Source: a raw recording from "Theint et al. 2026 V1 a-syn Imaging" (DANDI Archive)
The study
Lewy body dementias involve alpha-synuclein aggregates in cortical neurons and impaired visual perception. Thy1-jRGECO1a mice were injected in primary visual cortex (V1) with alpha-synuclein pre-formed fibrils, which seed aggregates, or a control solution, then imaged awake through a cranial window over the following months.

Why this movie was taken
It is one of many recordings made to compare spontaneous and visually evoked activity. Here an awake, head-fixed mouse faces a black screen 6 months after injection, with no visual stimulus; the file does not say which injection it received. Two-photon imaging, upper layers of V1. jRGECO1a brightens in neurons and their processes when they fire; it does not report aggregates. Left: fluorescence. Right: rise above baseline (dF/F against each pixel's 30th percentile), black 0% to white +96%; faint flickering grain is photon noise. Pixels 1.1 µm, each panel about 410 µm wide. 150 frames, 0.4 s apart (four 10 Hz frames averaged), 0 to 59.6 s, an excerpt of a 3000-frame recording. Frames rigidly aligned; motion in depth remains and bleaching is uncorrected. Averaging blurs fast events; the view may be rotated or mirrored.

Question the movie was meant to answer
Which cells or processes, if any, show spontaneous calcium signals, where, when, how often, and are they isolated or simultaneous?

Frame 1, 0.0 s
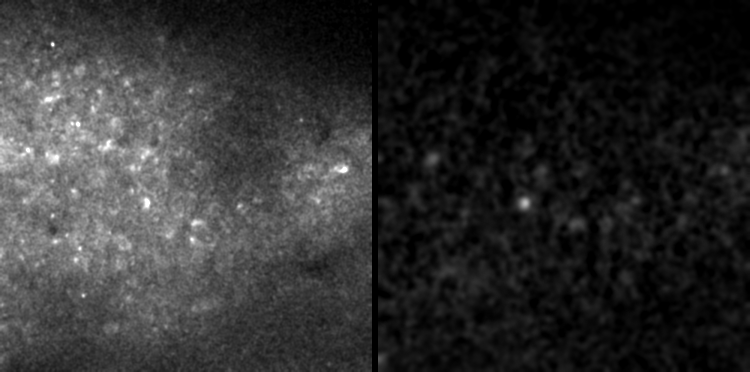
This is the neuronal network in the upper layers of an awake mouse's primary visual cortex: excitatory cell bodies embedded in neuropil, a dense felt of dendrites and axons. When a neuron fires, voltage-gated channels let calcium in, and jRGECO1a binds it and brightens. The signal rises within a fraction of a second and decays more slowly, so it reports spiking only indirectly. With a black screen, activity should come mostly from recurrent cortical circuits, thalamic input and the animal's arousal or movement. The study asks whether seeded alpha-synuclein aggregates alter such activity, but this mouse's injection is unknown and aggregates are not visible.

At this moment the network is mostly quiet. One compact source, about the size of a small soma, is clearly above its baseline and coincides with a bright structure in the fluorescence; it is probably a neuron already mid-transient. A second source is weakly raised, and a ring-shaped cell, its nucleus probably excluding the indicator, shows at most a faint rise. The surrounding neuropil shows no broad, synchronous rise. Many bright puncta stay near baseline, so brightness alone does not mean firing; some may be indicator accumulations or autofluorescent lipofuscin. The dim swaths probably lie beneath surface vessels or outside the well-labelled tissue.

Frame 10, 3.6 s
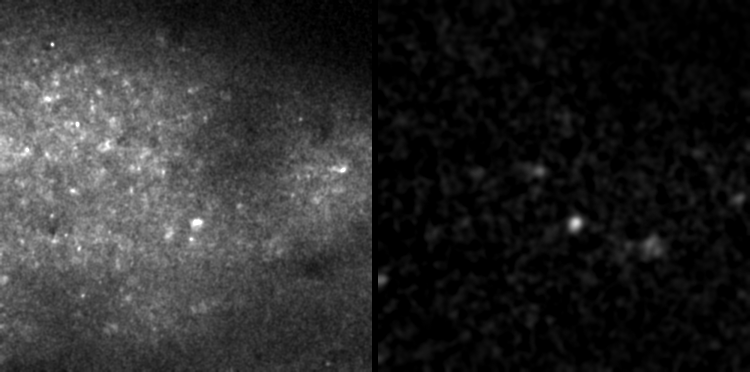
Different neurons take over in turn as the network's strongest signal, each for only a moment. The first cell falls back to baseline within one frame, together with its bright spot in fluorescence, while a second neuron about 65 µm away rises to roughly +50% at 0.4 s and is gone by 0.8 s. A fall this quick needs no special cause: in Thy1-jRGECO1a mice visual responses lose half their signal in about 0.11-0.18 s (PMC6181368), so a short burst can clear between two frames.

The source now dominant lies on the upper edge of the ring-shaped cell. It is near baseline at 2.4 s, about +50% at 2.8 and 3.2 s and +70% at 3.6 s. Because the indicator clears so fast, a signal held for over a second means that spikes keep arriving. Its compact, soma-like size suggests one cell body.

A broader, irregular patch nearby rises more slowly, starting faintly by 2.4 s or slightly earlier; it is probably dendrites or an out-of-focus soma. A few weaker spots overlap with these two, but most of the field stays quiet, so activity is sparse and only loosely coincident, not a network-wide event.

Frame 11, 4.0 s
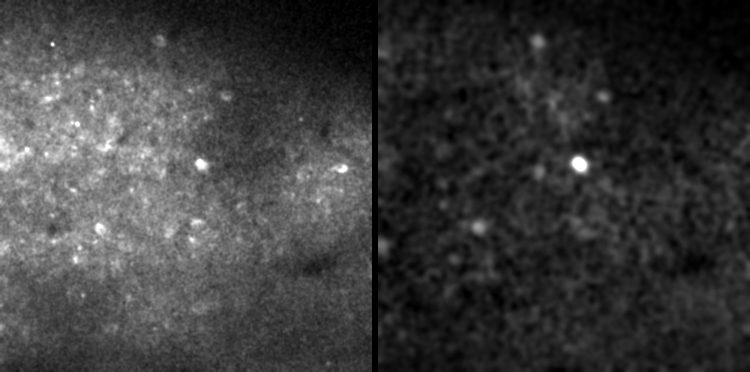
The network shifts within 0.4 s from one dominant cell to several simultaneous signals over a widespread rise. The strongest is a soma-sized source that was near baseline at 3.6 s and is now at least +190%, consistent with a burst of spikes in one neuron. Three weaker compact sources, tens of micrometres or more away, rise with it and match cell-like outlines newly brighter in fluorescence. The tissue between them rises to about 15-25% above baseline over nearly the whole field, most clearly in a patch above the main source, as neuropil would if many axons and dendrites were active together.

Shared input, perhaps from arousal or movement, could recruit scattered cells and neuropil together. The previous strongest cell has dropped to a trace, which jRGECO1a's fast clearance in these mice allows (PMC6181368). The fine structure away from the active cells is nearly unchanged, so a different depth coming into view is not the main cause, though a slight displacement may add to the rise. With only a few somata involved, this is tentative evidence of coordinated firing.

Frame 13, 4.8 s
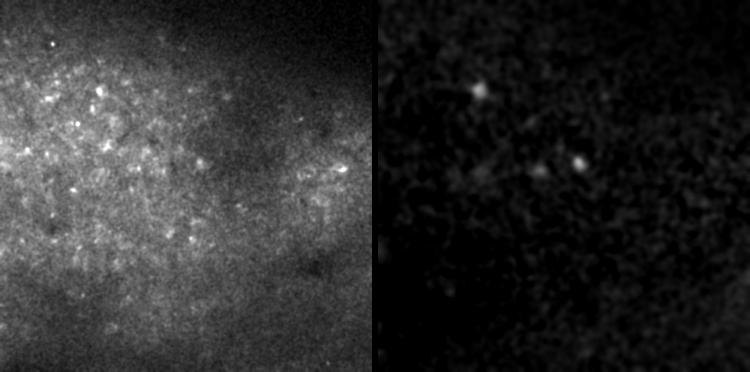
The brief, widespread rise ends, and activity narrows to a few neurons peaking one after another. The dominant cell stays far above the display limit at 4.4 s, then halves to about +75% by 4.8 s. Calcium clearance after a burst, by pumps and exchangers, explains the fall, and the strong signal at 4.4 s probably means firing continued into it. About 40 µm away, a compact source that was only weakly raised at 4.0 s peaks at 4.4 s and has mostly subsided by 4.8 s. A third source, farther off, is faint at 4.4 s and strongest at 4.8 s, so these transients overlap but are staggered. That could be a loose sequence or chance; synaptic coupling cannot be inferred from the order.

The neuropil rise fades across the field, as it would if a shared input had ended. One of the weaker sources at 4.0 s falls to almost nothing within 0.4 s, together with its bright outline in fluorescence, as a short burst would with an indicator this fast. Meanwhile the surrounding puncta hold their pattern, so movement in depth is not needed to explain the sequence.

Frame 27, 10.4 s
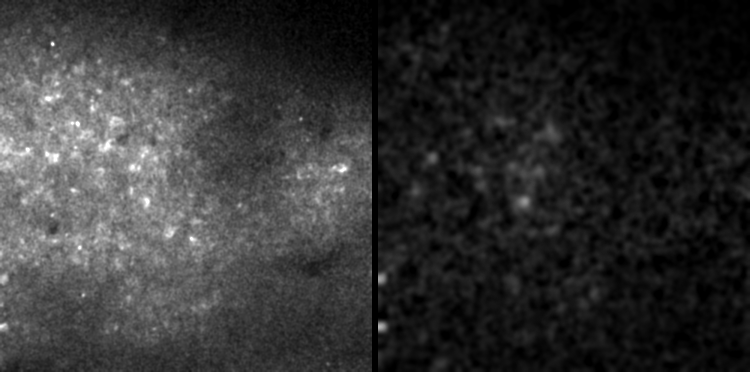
The network keeps firing sparsely, with activity passing between scattered neurons instead of recruiting the whole field. By 5.6 s the earlier dominant cell is near baseline, while its neighbour about 40 µm away has risen again at 5.2 and 5.6 s, as if it fired a second burst. A compact signal also emerges within a patch beside it; both fade by 6.8 s.

The most sustained signal then comes from a neuron in the tissue beyond the vessel-like shadow. It jumps to about +115% at 6.0 s, sags to +70% at 6.8 s, peaks again near +130% at 7.2 s and is halved by 7.6 s, always in one place. Since jRGECO1a clears in a fraction of a second, it must have kept spiking for over a second, in at least two bursts. At 7.6 s a cell about 90 µm away also rises. By 8.4 s signals have returned to the first side, where one small area is raised at 8.4 s and again from 9.6 to 10.4 s. Its peak lies nearly a cell diameter away the second time, so it may be two adjacent cells.

At 10.4 s a new source matches a newly bright soma-like structure amid a weak rise over the field, probably dendritic and axonal activity. Two sources cut off by the image border often come and go together, so they cannot be identified as cells. This looks like loosely staggered spontaneous firing, not a travelling wave.

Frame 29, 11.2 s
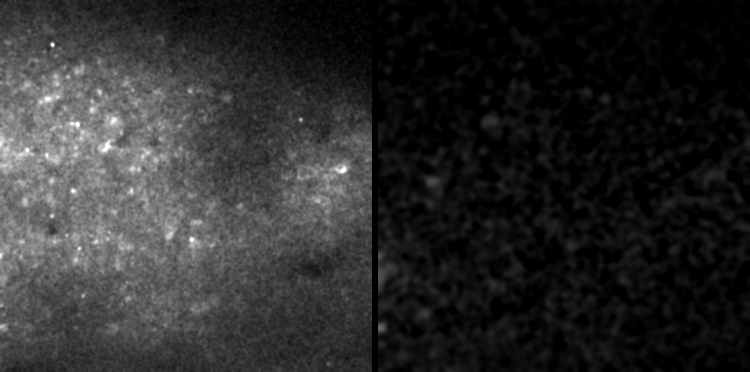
The network falls nearly silent. At 10.8 s almost no cell or patch of neuropil is above baseline, and by 11.2 s only two faint, roughly soma-sized sources have appeared, well apart, on the same side of the vessel-like shadow. One coincides with a rounded cell body in fluorescence, so it may be a weakly firing neuron. Both are barely above the noise and seen in one frame, so they are candidates only.

The source at 10.4 s, its bright soma-like outline and most of the accompanying rise all disappear within 0.4 s. With jRGECO1a losing half its signal in under 0.2 s in Thy1 mice (PMC6181368), a short burst need leave no tail here. The puncta and dark spots keep their pattern through the drop, so the same tissue plane has simply gone quiet, perhaps because a shared input was withdrawn.

The two border sources also weaken, the lower lagging the upper, which does not settle whether they are cells.

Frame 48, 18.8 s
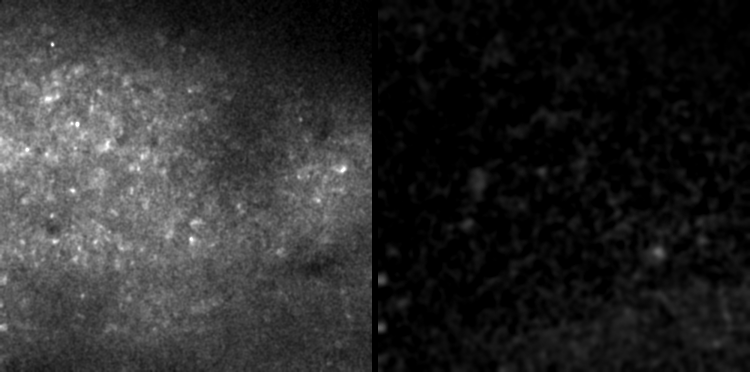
The network stays in its lull for about six seconds, broken by weak, scattered signals and by one strong burst. Faint sources appear beyond the vessel-like shadow at 12.4 s and at a few places on the labelled side between 12.8 and 14.4 s; these are brief, isolated candidates, perhaps a few spikes each. At 14.8 s one neuron in the labelled tissue leaps from baseline to the display limit, with a matching bright cell body in fluorescence, then falls to a trace in the same place at 15.2 s. No neighbour or neuropil joins it, so this is a clean single-cell burst, brief enough to clear within a frame. A fainter source about 40 µm away is present at 15.2 s.

The field is almost blank at 16.0-16.8 s. A soma-sized source in the dimmer tissue beyond the lower shadow is then faint from 17.6 s and stronger at 18.8 s, which fits repeated spiking. At 18.4 s three sources rise together on the labelled side, among them the neuron beside the shadow that dominated at 4.0 s and its neighbour about 40 µm away; they are mostly gone at 18.8 s. A diffuse rise with fine linear features grows in the dim tissue meanwhile. It could be neuropil or a displaced process, and cannot be assigned to either.

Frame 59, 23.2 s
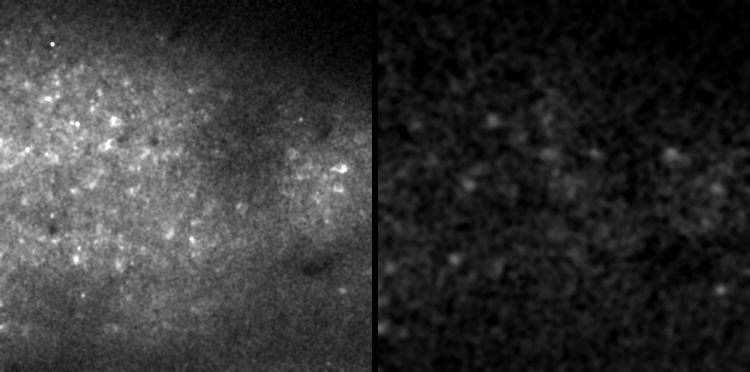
The network leaves its lull with two short bouts of scattered firing, separated by near silence. At 19.6 s the neuron beside the vessel-like shadow is strongest, near +90%, and matches a newly bright spot in fluorescence; it falls to a third of that at 20.0 s and is gone by 20.4 s. A neuron beyond the shadow, about 130 µm away, rises with it, peaks at 20.0 s, stays up at 20.4 s and is only faint at 20.8 s. Another cell peaks at 20.4 s and leaves a weak trace at 20.8 s. With an indicator that halves in under 0.2 s (PMC6181368), the neuron that stays up for about a second was probably still spiking.

By 21.6 s almost nothing is raised. One source in the lower labelled tissue then appears at 22.4 s, peaks at 22.8 s and weakens by 23.2 s, when several weak, widely spaced sources join it over a faint rise of roughly 10-20% across the field. Shared input to cells and neuropil could do this; the fine structure of the tissue does not change, so movement in depth is a poor explanation.

The source in the dim tissue persists at 19.2 s before fading, which supports repeated spiking there, while the diffuse rise below it wanes more gradually.

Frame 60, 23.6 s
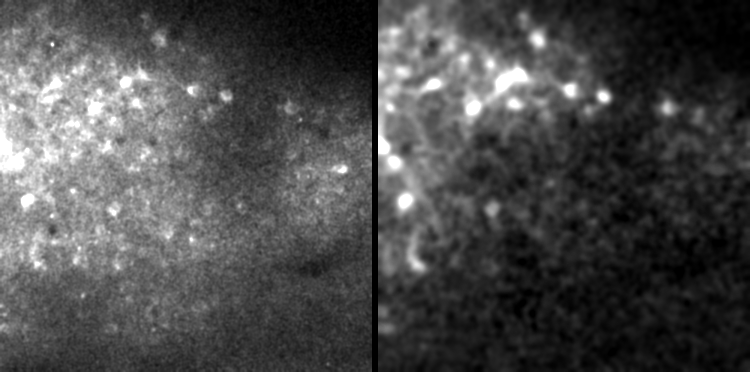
The network switches within 0.4 s from weak, scattered activity to its strongest coordinated event so far. About ten soma-sized sources on one side of the vessel-like shadow reach or approach the +96% display limit together, some with tapering processes, probably dendrites filling with calcium. The neuropil around them jumps from about 10% to 40% above baseline, while the lower tissue and most of the area beyond the shadow hardly change, apart from two weaker sources. Shared input, perhaps from arousal or movement and amplified by recurrent excitation, could recruit neighbouring neurons this way; the frame averaging hides any firing order.

Most of the active somata are newly visible, as expected of neurons that are dim at rest and brighten when they fire. The puncta and dark spots outside them stay put, and about nine tenths of the tissue's fine structure is unchanged. A shift in depth therefore cannot be the main cause of the synchrony, although a slight displacement may accompany it, as it might if the animal moved.

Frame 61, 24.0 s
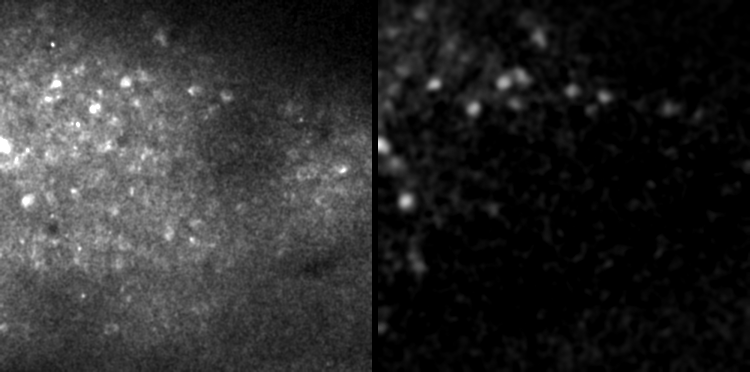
The coordinated event is already subsiding, and it fades in place. Nearly every strongly raised soma from 23.6 s is still above baseline at the same position, on average at about half of its peak, and the large merged source separates into two adjacent cells. Calcium clearance after a shared burst would leave this kind of tail, so near-simultaneous firing of a local group is well supported. The loss of half in 0.4 s is somewhat slower than the 0.11-0.18 s reported for visual responses in these mice (PMC6181368), so some spiking probably continued after the peak.

The cells fade unevenly: two near the image border and a few others remain strongest, while one beside the merged pair and the weaker sources beyond the vessel-like shadow are faint. This could reflect different spike counts.

The tapering processes and neuropil fall almost to baseline, from about 40% to under 10%, faster than the somata. Thin processes generally clear calcium faster because of their high surface-to-volume ratio, and input may have ended. The fine structure of the tissue is as it was before the event, so the drop is not a change of plane.

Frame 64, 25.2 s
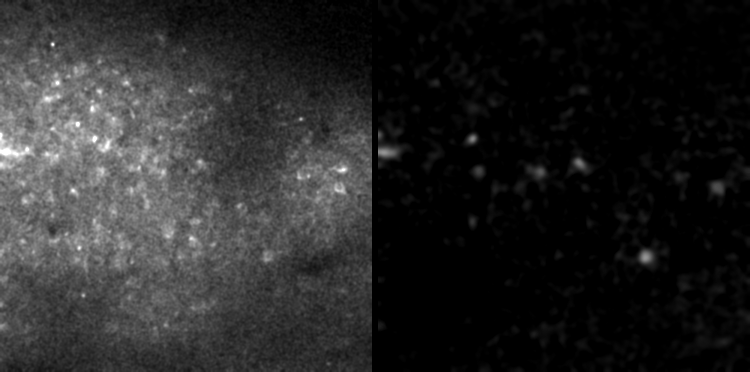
The network moves from group firing back to a few staggered neurons. The cells of the 23.6 s event keep fading in place: several are still weakly raised at 24.4 s, and almost all are at baseline by 25.2 s. This decay over about 1.5 s fits calcium clearance and further supports real shared firing.

Meanwhile a soma-sized source beside the vessel-like shadow, near baseline at 24.0 s, exceeds the display limit at 24.4 s, stays there at 24.8 s and is weak at 25.2 s, with a matching fluorescent spot. It probably fired a burst just after the group, so it is one of the more credible single-cell transients. As it fades, a neuron about 125 µm away, below the shadow, strengthens from a faint trace at 24.8 s, and a ring-shaped soma beyond the shadow rises weakly.

Two small nearby sources persist from 24.4 to 25.2 s, perhaps with low spiking. A faint, broad neuropil rise at 24.4 s is gone by 25.2 s. Changing puncta and a newly elongated border signal suggest residual movement, so the handover order remains tentative.

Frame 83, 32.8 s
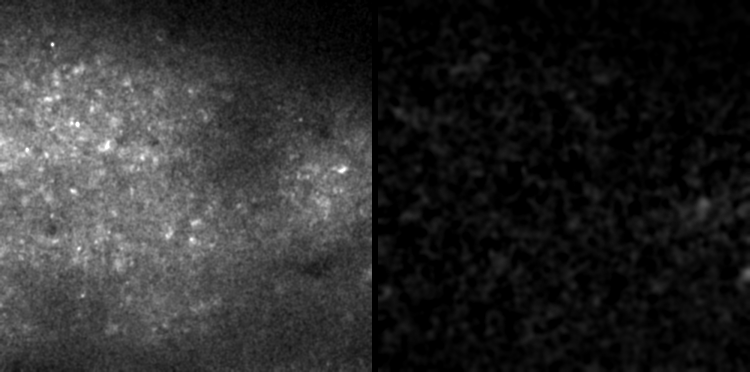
The network settles into sparse firing, mostly weak, with no repeat of the group event. Nearly all the 25.2 s sources are gone by 26.4 s, when three others, far apart, are raised. Two match soma-like fluorescent spots on the strongly labelled side, the stronger held near +65% at both 26.0 and 26.4 s, and the third is near the image border. By 27.6 s nothing exceeds baseline. Weak activity returns at 28.8 s, including at two of the 26.4 s positions, so those cells may have fired twice; the silent frames between argue against one long decay. At 29.6 s one neuron near the edge of the labelled tissue fires alone, rising from baseline to about +65% with a bright cell body in fluorescence and vanishing by 30.0 s. This is the clearest isolated burst of the interval, and such a quick end suits an indicator that halves in under 0.2 s (PMC6181368). At 30.4 s the field is nearly quiet again.

At 31.6 s two ring-shaped somata appear, one beside the vessel-like shadow and one beyond it. The first is gone by 32.0 s. The second is also near baseline at 32.0 and 32.4 s but weakly raised in place at 32.8 s, so it probably fired again instead of decaying slowly. It lies about 20 µm from the ring seen at 25.2 s, so it is probably another neuron. Faint diffuse rises at 28.8 and 31.6 s could be neuropil activity.

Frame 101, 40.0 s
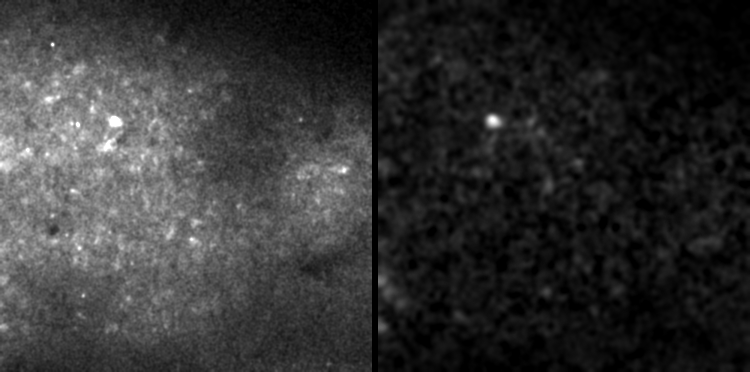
The network continues to fire one or a few cells at a time, and the best-followed neuron of this phase lies beside the vessel-like shadow. It is weakly raised from 36.4 to 37.2 s, peaks near +55% at 37.6 s, is still about +45% at 38.0 s and near baseline at 38.4 s, with a weak signal again at 38.8 and 39.2 s. Its fluorescent spot brightens while a neighbouring punctum stays steady, so movement is a poor explanation. Low spiking, then a burst of roughly a second, clearance and renewed low spiking would fit. It sits where the cell that peaked at 3.6 s was, so the same neuron has probably fired again.

Two small sources in the dimmer lower tissue, about 80 µm apart, appear at 35.2 and 38.8 s with matching spots; the second leaves a weaker signal at 39.2 s. A third cell on the labelled side is raised at 36.0 s and fainter at 36.4 s.

By 40.0 s a different soma-sized source on the strongly labelled side is near the display limit and much brighter in fluorescence, probably a strong burst. A rise of about 10-15% over the whole field accompanies it, perhaps neuropil driven by a shared input. It is too uniform to place in particular processes, but the tissue's fine structure stays essentially the same, which argues against a depth shift.

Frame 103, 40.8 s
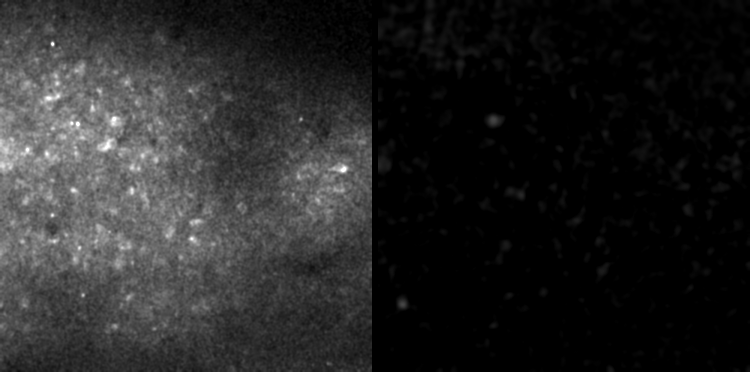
The neuron that dominated at 40.0 s completes a transient while the rest of the network goes quiet. It stays near the display limit at 40.4 s, then falls to a weak signal in the same place by 40.8 s, and its fluorescent spot dims with it. Holding that level for two frames implies continued spiking, since the indicator alone would have faded; the sudden fall then marks the end of the burst and calcium clearance. This is one of the better-supported single-cell events, and the adjoining bright structure persists throughout.

The field-wide rise weakens at 40.4 s and is gone by 40.8 s, when nearly the whole field sits at baseline. The fine structure of the tissue is unchanged through this drop, so it is more likely a waning of shared input to the neuropil than a shift in depth.

A weak source about 105 µm away, the neuron beside the vessel-like shadow, is faint at 40.0 s and clearest at 40.4 s, and another appears in the dimmer lower tissue at 40.8 s. The latter remains a candidate only, with no sign of group recruitment.

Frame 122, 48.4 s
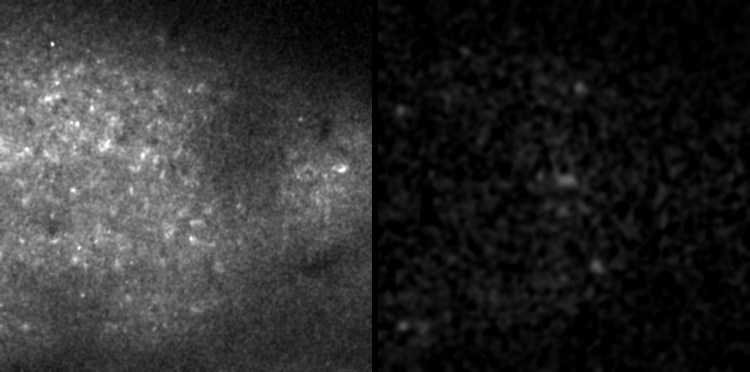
The network stays sparse, with one short scattered bout and one neuron that appears to fire twice. At 41.2 s a cell in the labelled tissue rises to about +50%; by 41.6 s it is fading while three others join on the labelled side, including the neuron beside the vessel-like shadow that peaked at 37.6 s. By 42.0 s only weak traces remain, and by 43.2 s the field is essentially silent. At 44.8 s a soma-sized source on the strongly labelled side rises to about +55% together with another beyond the shadow, each matching a newly bright fluorescent spot. Both are at baseline by 46.0 s, then return in place at 47.2 s, the first clearly and the second faintly; the first is still strong at 47.6 s. More than a second of silence between them makes these separate bursts, perhaps under intermittent shared input.

A neighbour about 45 µm away is also raised at 47.2 s, but by 48.4 s all three have faded and several weak sources elsewhere replace them. A faint, mottled rise spreads over the labelled tissue, possibly neuropil activity. Some puncta change slightly in that frame, and a ring-shaped soma beyond the shadow becomes clearer without an evident rise, so a small movement may contribute there.

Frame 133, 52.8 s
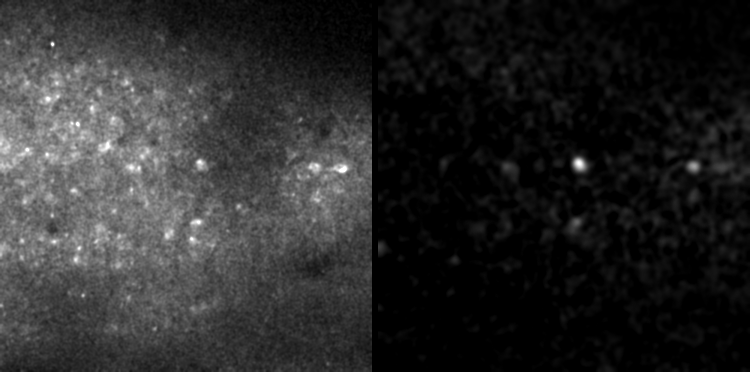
The network stays sparse, but one neuron beside the vessel-like shadow fires, subsides to a trace and then fires harder, the clearest repeat so far. After near silence at 49.2 s, it is about +80% at 50.0 s, +60% at 50.4 s and only a trace from 50.8 to 52.0 s, all in one place. At 52.4 s it leaps to about +150% and at 52.8 s is still about +110%, with a brighter fluorescent spot. Since jRGECO1a clears in well under a second, the long weak plateau is probably low-rate spiking, and the rebound a second, larger burst. Several puncta stay steady, so a depth shift is a poor explanation.

A neighbour about 40 µm away follows a different course: it is faint at 50.8 s, grows until 52.0 s and has fallen sharply by 52.4 s. This opposite timing shows separate spiking, since shared movement would have changed both together.

A neuron beyond the shadow, about 125 µm away, joins the second burst at 52.4 s, near +100%, and is weaker but still raised at 52.8 s, perhaps through common input; the neuropil around it also rises briefly at 52.4 s. The broad faint rise at 50.0 s has faded by 50.4 s.

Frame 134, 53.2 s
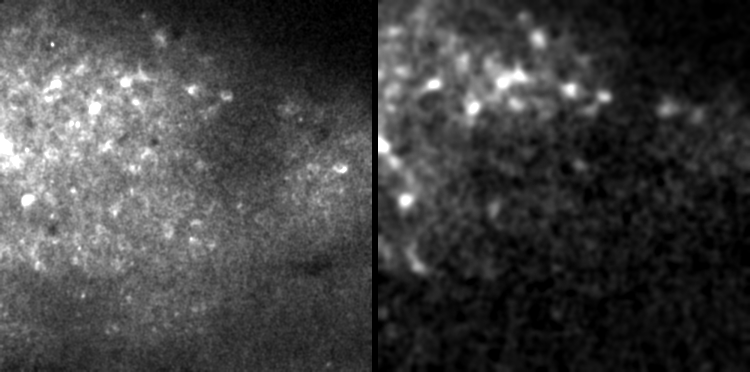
The network switches within 0.4 s from one or two active cells to a second strong group event, about 30 s after the first. Roughly eight soma-sized sources on the strongly labelled side, near baseline at 52.8 s, now approach or exceed the display limit together. Some bear tapering processes, and the neuropil around them rises to about 30% above baseline, while the lower tissue rises only about 10%. These are the same cells as at 23.6 s: the close pair, the strong cells at the image border, the weaker sources beyond the vessel-like shadow and even a curved process return in place. The same local group has fired again, probably through shared arousal- or movement-related input amplified by recurrent excitation.

The neuron dominant at 52.8 s drops from about +110% to +45%, and its partner beyond the shadow fades too. Clearance alone explains this, because jRGECO1a in Thy1 mice halves in under 0.2 s (PMC6181368); both bursts had simply ended as the group fired. Puncta and dark spots outside the active cells stay put and about nine tenths of the fine structure is unchanged, so a depth shift is not the main cause of the repeat, although slight movement may accompany it.

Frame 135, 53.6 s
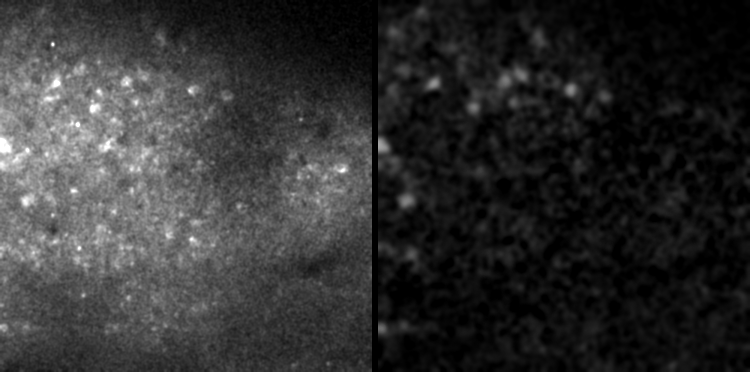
The second group event subsides as the first did, fading in place. The strongest somata on the labelled side remain above baseline where they were at 53.2 s, on average at a little under half of their peak, and the close pair now resolves into two cells. The first event also halved in 0.4 s, so the same group of cells has twice fired together and cleared its calcium at the same pace. This makes near-simultaneous firing the best reading of both events.

The tapering processes and surrounding neuropil fall most of the way to baseline, and the weak sources beyond the vessel-like shadow fade. Thin processes probably clear calcium faster, and the shared input may have ended. The fine structure of the tissue is normal in this frame, so the loss comes from the cells and not from a change of depth. The neuron dominant at 52.8 s does not recover, as expected if its own burst had finished. A new weak source at the lower border is unreliable.

